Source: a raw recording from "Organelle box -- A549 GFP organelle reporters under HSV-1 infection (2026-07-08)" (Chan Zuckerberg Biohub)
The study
Live A549 human lung adenocarcinoma cells, each well carrying one GFP-tagged organelle marker, were left uninfected or infected with mCherry-tagged herpes simplex virus 1 (HSV-1) at MOI 3 and imaged on a spinning-disk confocal every 3 h.

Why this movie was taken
It is one of 32 infected fields (wells B1, C1) filmed with the endoplasmic reticulum marker SEC61B, alongside 18 uninfected fields (wells A1, D1). The collection lets organelle, nucleus and cell shape be compared with and without virus; this field was not chosen for what it shows. Top left: GFP-SEC61B, maximum projection that may not span the whole cell depth. Top right: label-free phase, one plane. Bottom left: viral mCherry, which fills infected cells, one plane. Bottom right: Hoechst (DNA), one plane. Seven frames at 0, 3, 6, 9, 12, 15 and 18 h after virus was added; 0.351 µm per pixel. Contrast is fixed, with gamma 0.7 for fluorescence; the brightest parts can saturate. Bleaching, drift and focus are uncorrected. Cells can move, divide or detach unseen between frames.

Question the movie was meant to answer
Do the ER marker, cell shape, viral mCherry and nuclear DNA signal change over 18 h after virus is added, and if so when and in which cells?

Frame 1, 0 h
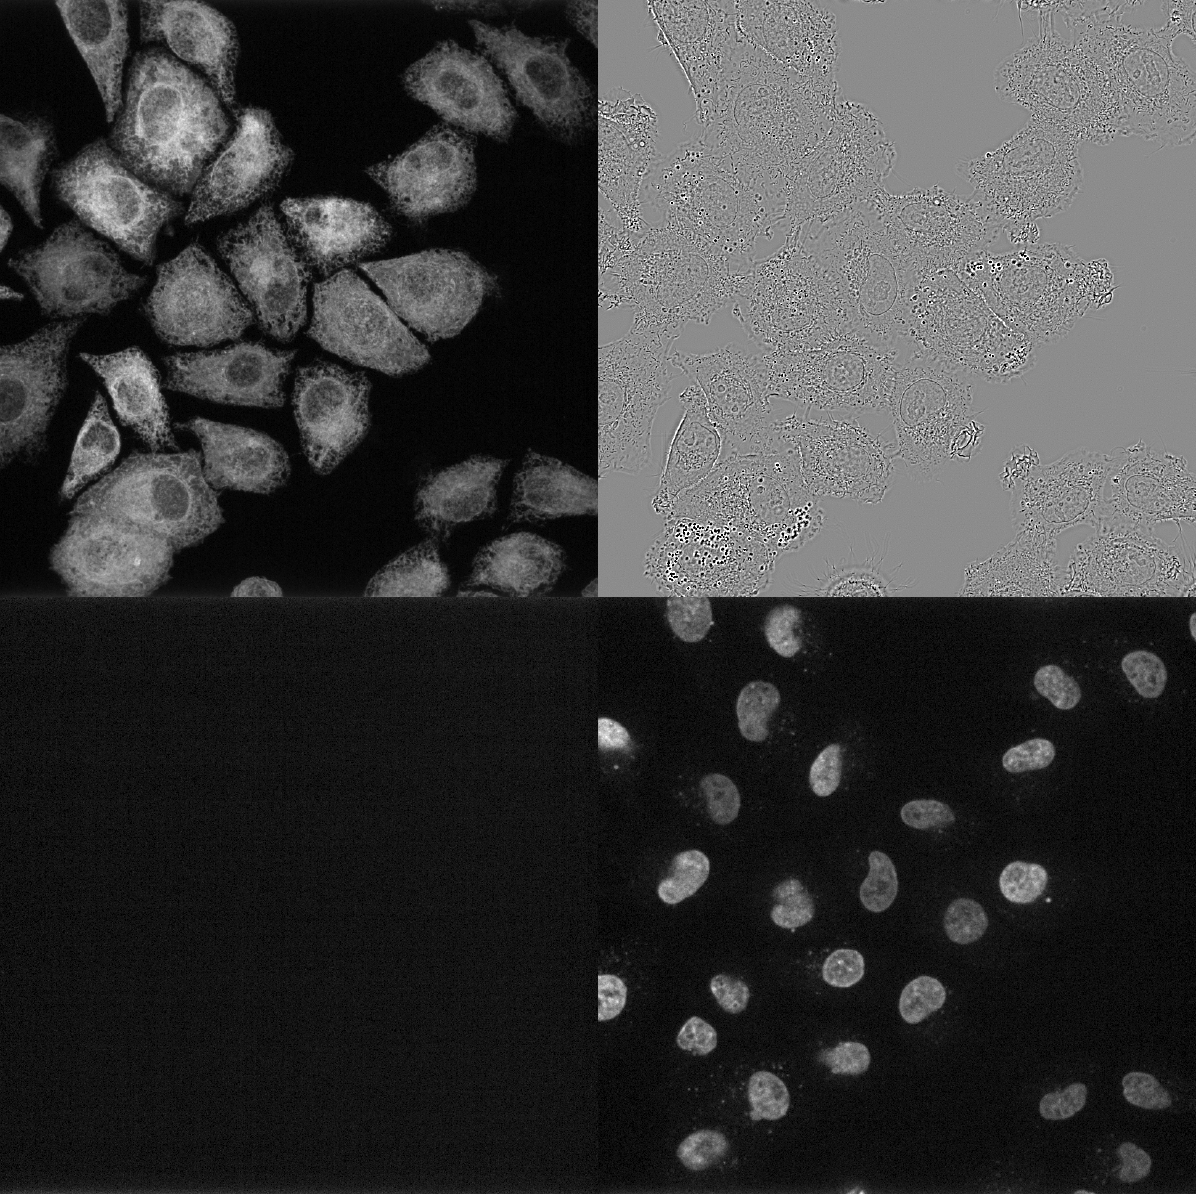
These A549 cells are still running their own programme: they lie flat in loose epithelial islands, with the ER spread through each cytoplasm and no viral gene expression detectable. SEC61B is a subunit of the translocon, the channel through which ribosomes feed secretory and membrane proteins into the ER, so its GFP tag marks the ER membrane and the nuclear envelope continuous with it. The marker rims many nuclei, is dense around them and thins into a lacy peripheral network; its level varies between cells, probably reflecting expression and thickness. Hoechst shows smooth oval or bean-shaped nuclei with mottled chromatin and dark gaps that are probably nucleoli. One rounded cell at the lower edge, fringed by fine retraction fibres, may be in mitosis.

HSV-1 is known to deliver its genome to the nucleus, transcribe and replicate it there, push host chromatin aside, and use the ER to make its glycoproteins; capsids leave through the nuclear envelope. The experiment asks whether this burden alters the ER, the nucleus and cell shape. No cell shows mCherry above background, as expected at 0 h: even if particles have bound, the reporter has had no time to accumulate. At MOI 3, about 95% of cells would be infected if entry were random, though probably not in synchrony.

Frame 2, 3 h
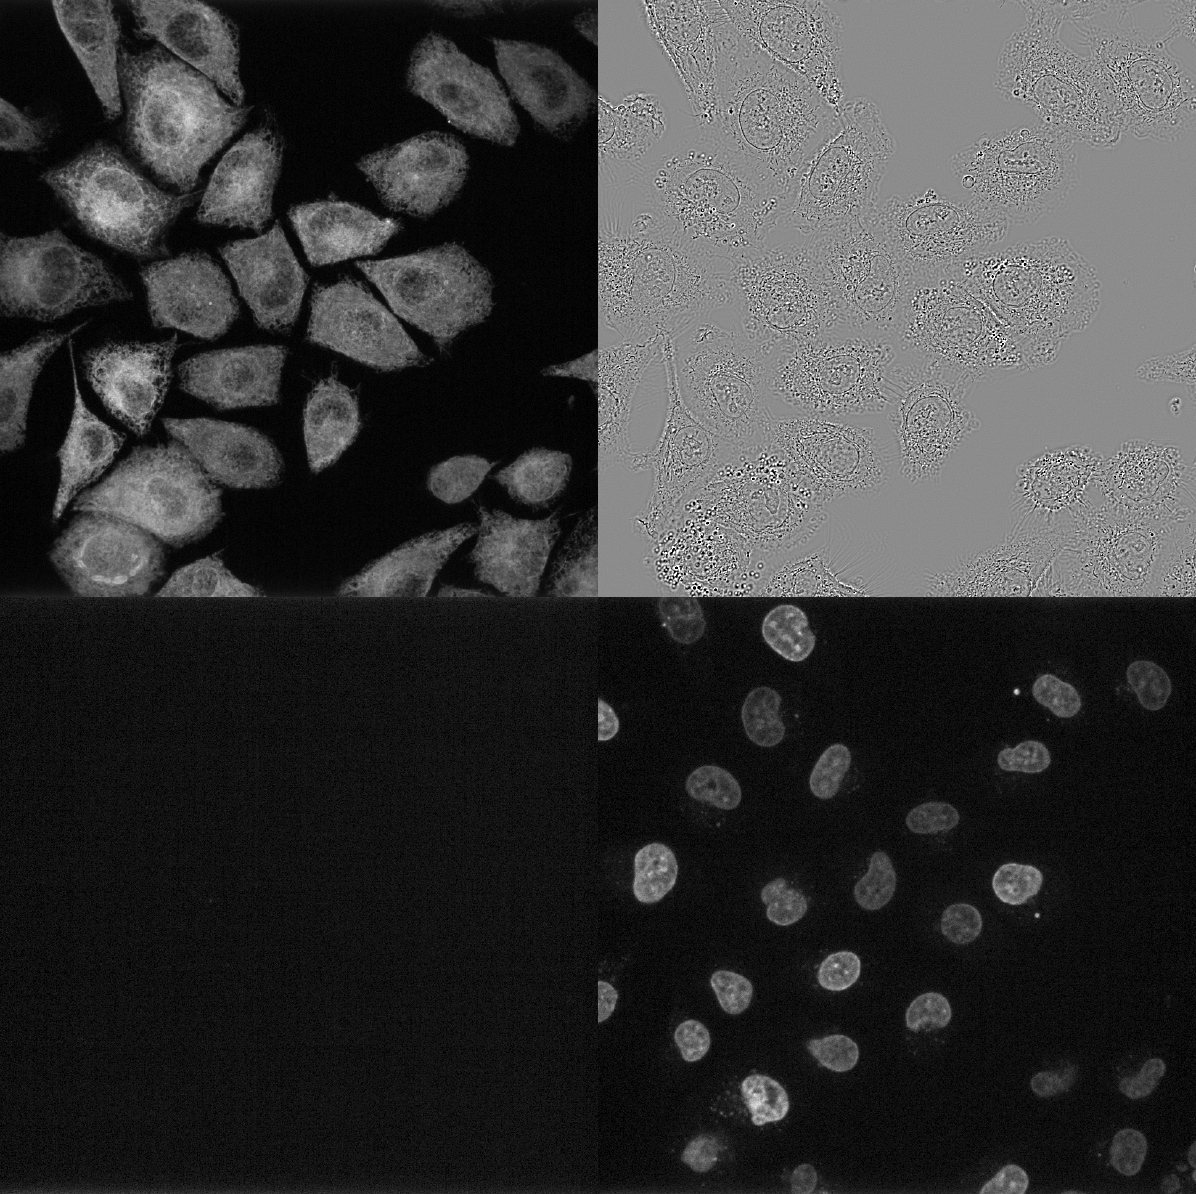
The cells are still behaving mostly as motile, adherent epithelium, and none has produced detectable viral mCherry. They cover about half of the field, almost as at 0 h, so no general loss of spreading has begun. At 3 h incoming genomes could already be in nuclei, with immediate-early genes running, but the reporter cannot yet show it. Nuclei keep smooth outlines and mottled chromatin, with no sign of chromatin being displaced; their crisper rims may be focus.

Shape changes are local. A cell at the island's right edge has narrowed, leaving retraction fibres, two small cells nearer the lower right have contracted, and a spindle cell has extended a long process. Ordinary migration could explain these, although early infection is possible. The rounded cell at the lower edge has spread and now shows an interphase nucleus, consistent with mitotic exit, but no division was seen.

In the lower-left, vesicle-rich cell, SEC61B now forms thick, segmented arcs around the nucleus where only a small bright spot was visible before. This is probably locally stacked ER, which tagged ER proteins, Sec61 fusions included, can induce in other cells (PMC2737311), so it need not be viral.

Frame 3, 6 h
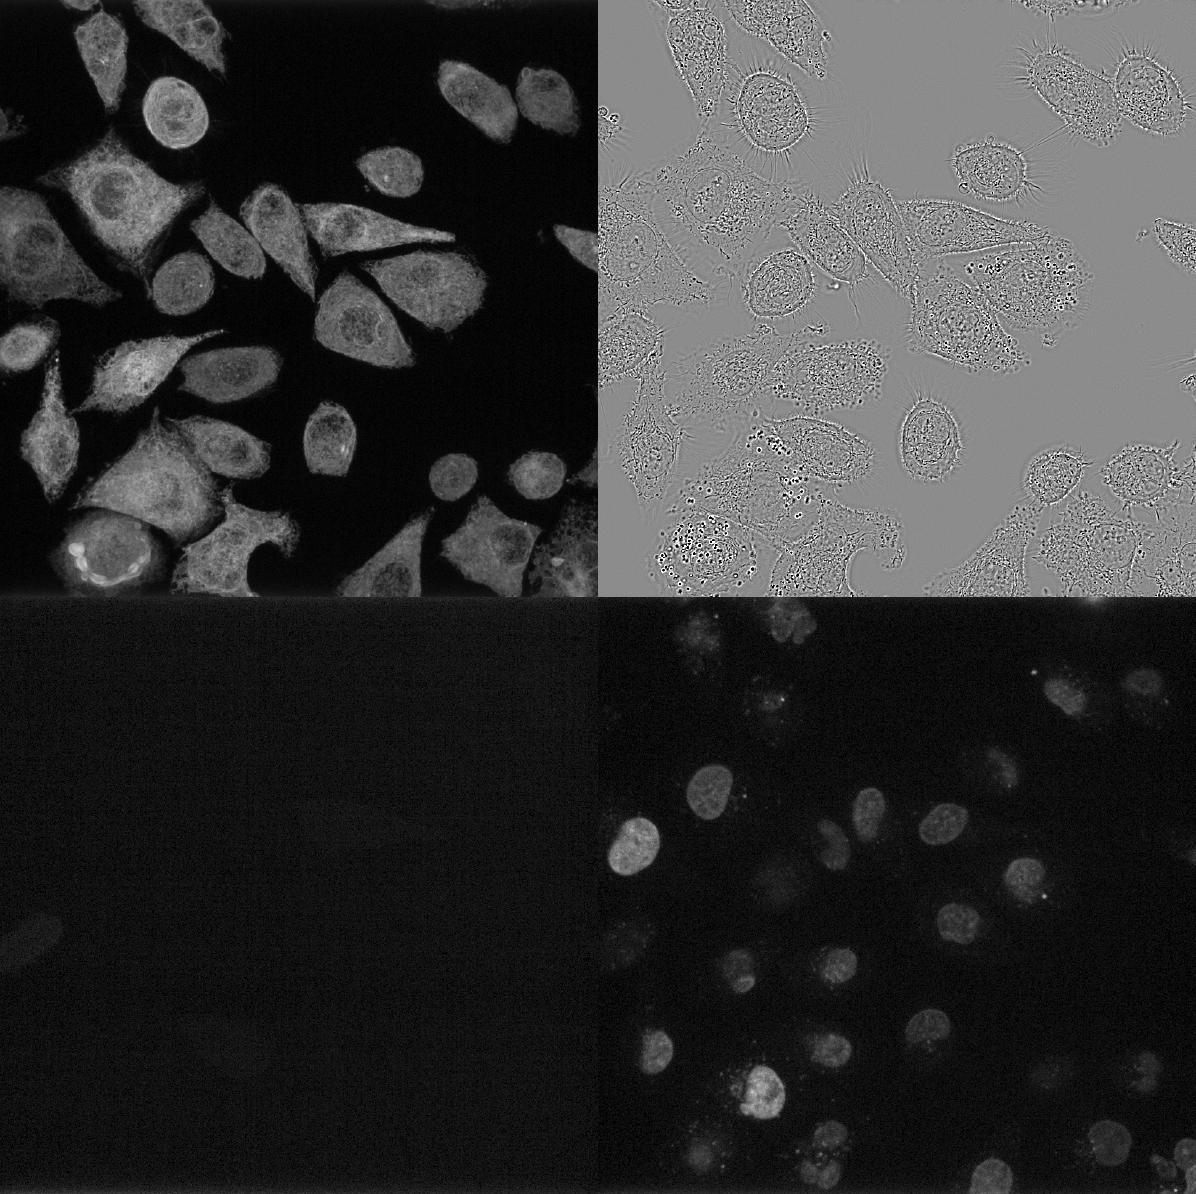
Infection now probably shows as a loss of spreading in many cells, while viral gene expression is only reaching detectability. Faint mCherry fills a compact cell at the left edge, with barely perceptible signal in the elongated cell of the central island and in the oval cell beside the large lower-left cell. Formerly spread cells have contracted into ovals or discs fringed with retraction fibres, the island has opened gaps, and cell cover has fallen from about 50% of the field at 3 h to 42%. Two uninfected fields gained cover over the same interval, while fields from two infected wells lost it, so the contraction goes with virus addition and shared handling is an unlikely cause. It precedes visible reporter in most cells. Its mechanism is open: in fibroblasts wild-type HSV-1 leaves many focal adhesions intact at 8 h (PMC5215335), so actin or tension changes are as plausible as adhesion loss. Mitosis cannot be the general cause because several contracted cells keep a nuclear outline. Several large cells on the left remain spread.

SEC61B is more compact in rounded cells, as expected when the same ER occupies a smaller, thicker body. In the lower-left cell, the perinuclear arcs have thickened into bright lumps, still without clear mCherry. Many nuclei look dim or blurred, probably because rounding lifted them out of the Hoechst plane, so DNA loss cannot be inferred.

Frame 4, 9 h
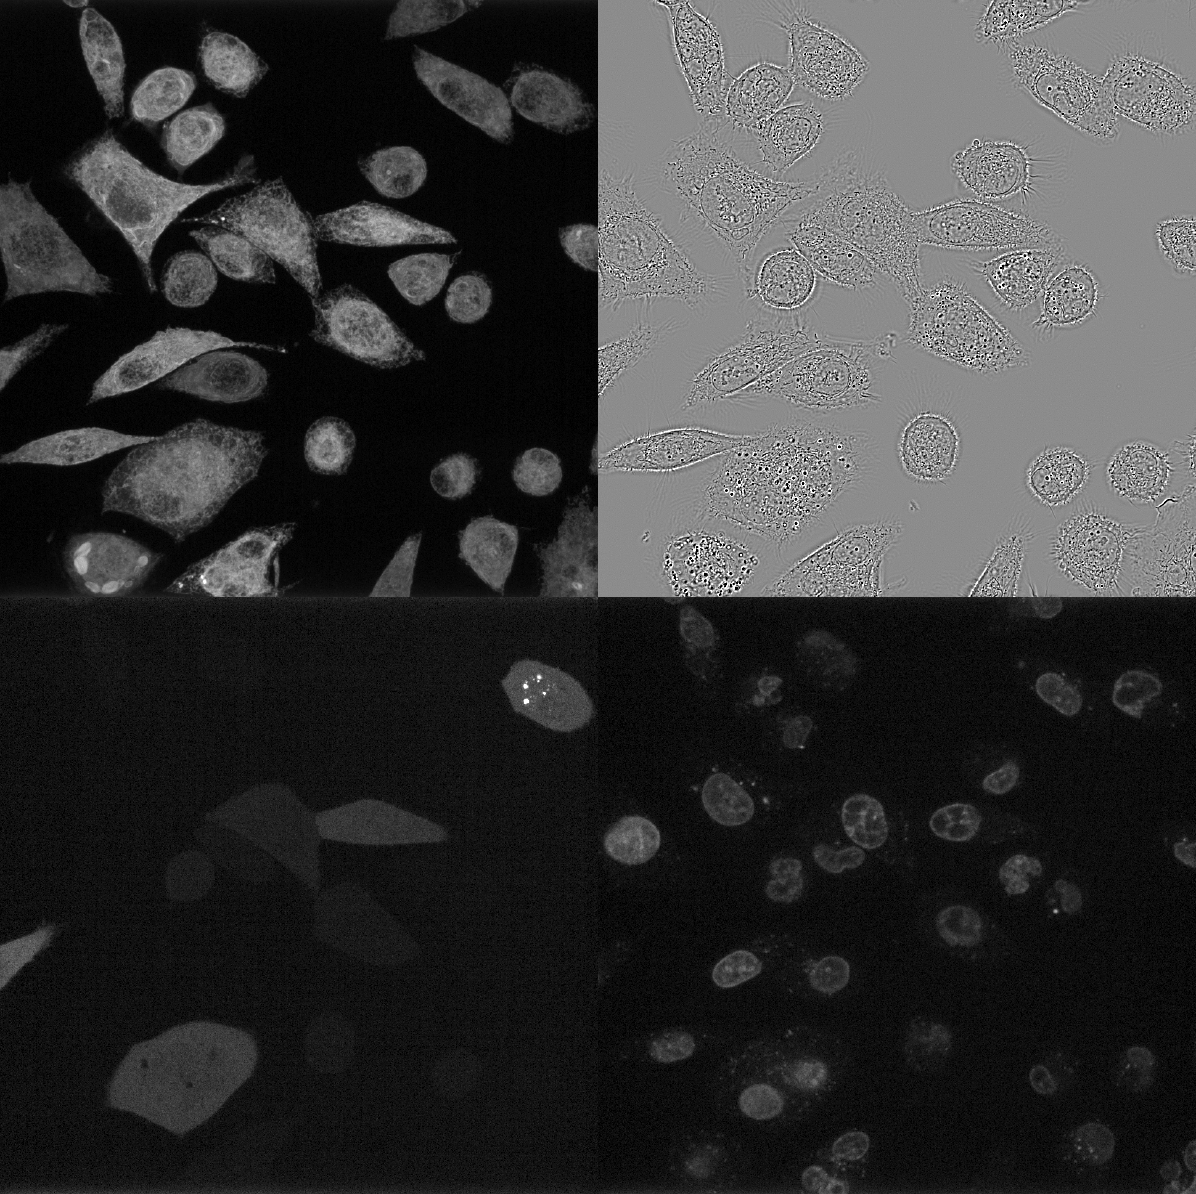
Viral gene expression has now become clear, but cells are at very different stages. mCherry fills the left-edge and upper-right cells most strongly, and in the upper-right cell bright puncta overlie the nuclear region. It also fills the large vacuole-rich lower-left cell and the island's spindle cell, with fainter signal in several neighbours. In the upper-right and central positive cells, Hoechst forms rims and strands around dark spaces. Viral replication compartments probably displace chromatin this way; in other cells marginalisation proceeds as those compartments grow between 6 and 11.5 h (PMC6832731). Sharper focus contributes, because some nuclei without clear mCherry look similar.

The cells continue to contract overall, covering about 37% of the field, yet individual shape is a poor guide: the upper-right cell and a central one have respread while accumulating mCherry. Two contracted cells have replaced one at the island's right edge, and two have replaced the rounded upper-left cell, so unseen divisions are likely.

The large lower-left cell now has two nuclei inside one outline evenly filled with mCherry, where at 6 h it lay beside a separate, faintly positive oval cell. Fusion is the likeliest reading, though overlap is not excluded. SEC61B remains reticular in positive cells, while the coarse ER lumps persist in the vesicle-rich lower-left cell without clear mCherry, weakening a viral explanation.

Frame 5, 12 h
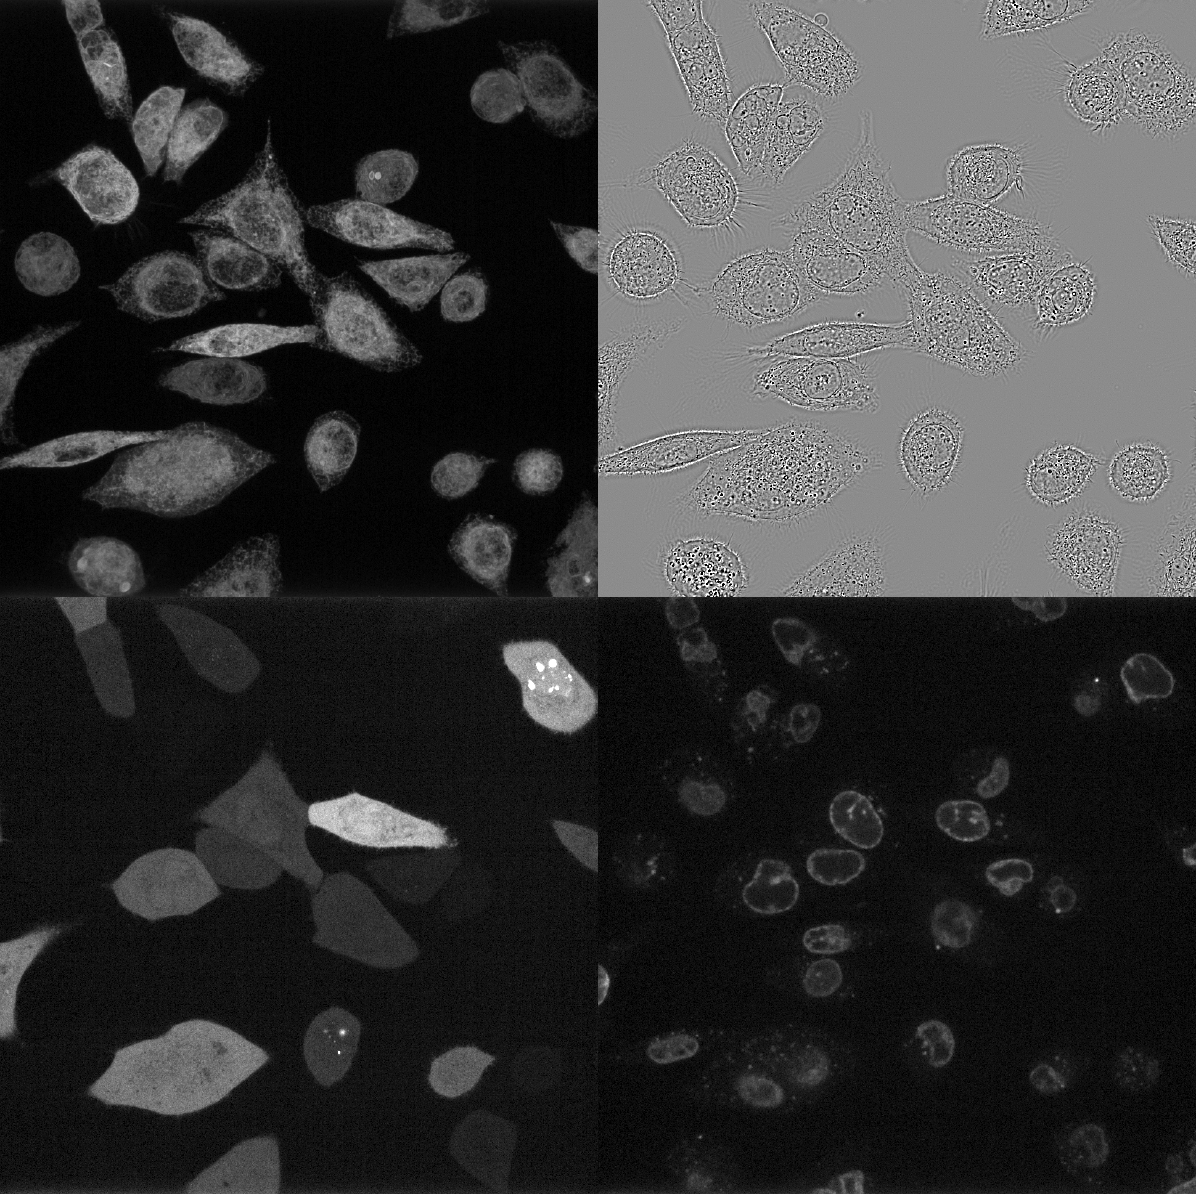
Viral gene expression is accelerating and now reaches most cells, though unevenly: about two-thirds of the cell area is mCherry-positive, against roughly a quarter to a third at 9 h. mCherry rises steeply in the island's spindle cell and becomes clear in several cells that were dark or barely positive, including those at the upper left. Sharp steps in mCherry persist between touching cells, as with the spindle cell and its neighbour, so they are not freely sharing cytoplasm. Differences in genome dose or entry time probably explain the spread.

In the upper-right cell, the nuclear mCherry puncta have enlarged and Hoechst now outlines a nearly hollow nucleus; the dimmer lower-central oval cell has gained bright puncta too. Several positive island nuclei likewise have thin rims, while nuclei of mCherry-dark cells and of uninfected fields mostly do not, strengthening the case for chromatin displacement by growing replication compartments. The puncta's composition is unknown.

Rounding remains separable from reporter level: the central disc has respread while brightening, whereas two large left-hand cells without clear mCherry have pulled in, one into a smooth disc. SEC61B stays reticular in spread positive cells, so no common ER collapse is visible. The vesicle-rich lower-left cell's ER lumps have shrunk to a few spots, still without clear mCherry, suggesting a reversible arrangement unrelated to strong viral expression.

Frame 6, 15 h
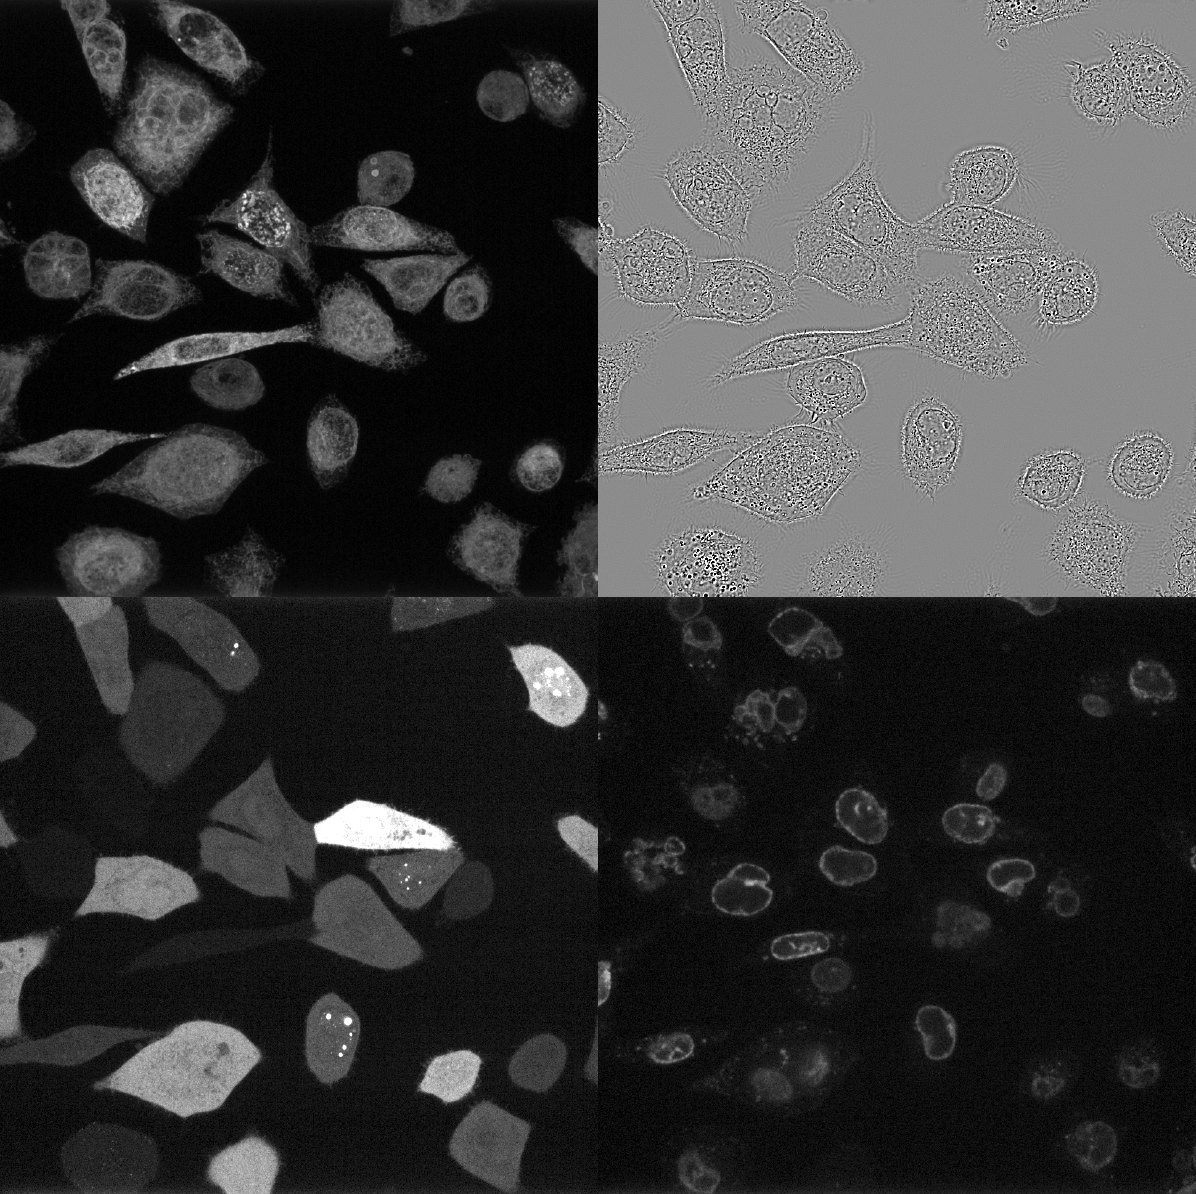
Late infection is now probably remodelling the ER in some cells while viral gene expression keeps spreading. The central triangular cell, its lower neighbour and the upper-right cell, all mCherry-positive, have gathered SEC61B into bright granules within or around the Hoechst rim; the projection cannot say whether they lie over the nucleus or in folds of its envelope. HSV-1 capsids are known to bud through the inner nuclear membrane, which is continuous with the ER (PMC8146395), so a disturbed envelope is a possible cause. The brightest spindle cell lacks obvious granules, so reporter level does not predict them. A contracted left-hand cell that is barely positive has instead drawn its SEC61B into a dense mesh over the nucleus.

mCherry puncta have enlarged in the lower-central oval cell, and fine specks seen at 12 h in the spindle cell's lower neighbour and an upper-left cell have become bright puncta. Several cells that were dark at 12 h are now faintly positive, but a few remain dark.

Two touching upper-left cells have become one broad cell with several nuclear compartments and uniform faint mCherry. They came from one cell that rounded at 6 h and was two by 9 h, so they are probably sisters that rejoined, by failed cytokinesis or viral fusion. The left-hand disc, still nearly dark, shows clustered small nuclei separated by SEC61B-lined partitions; its rounding at 12 h was therefore probably an abnormal mitosis.

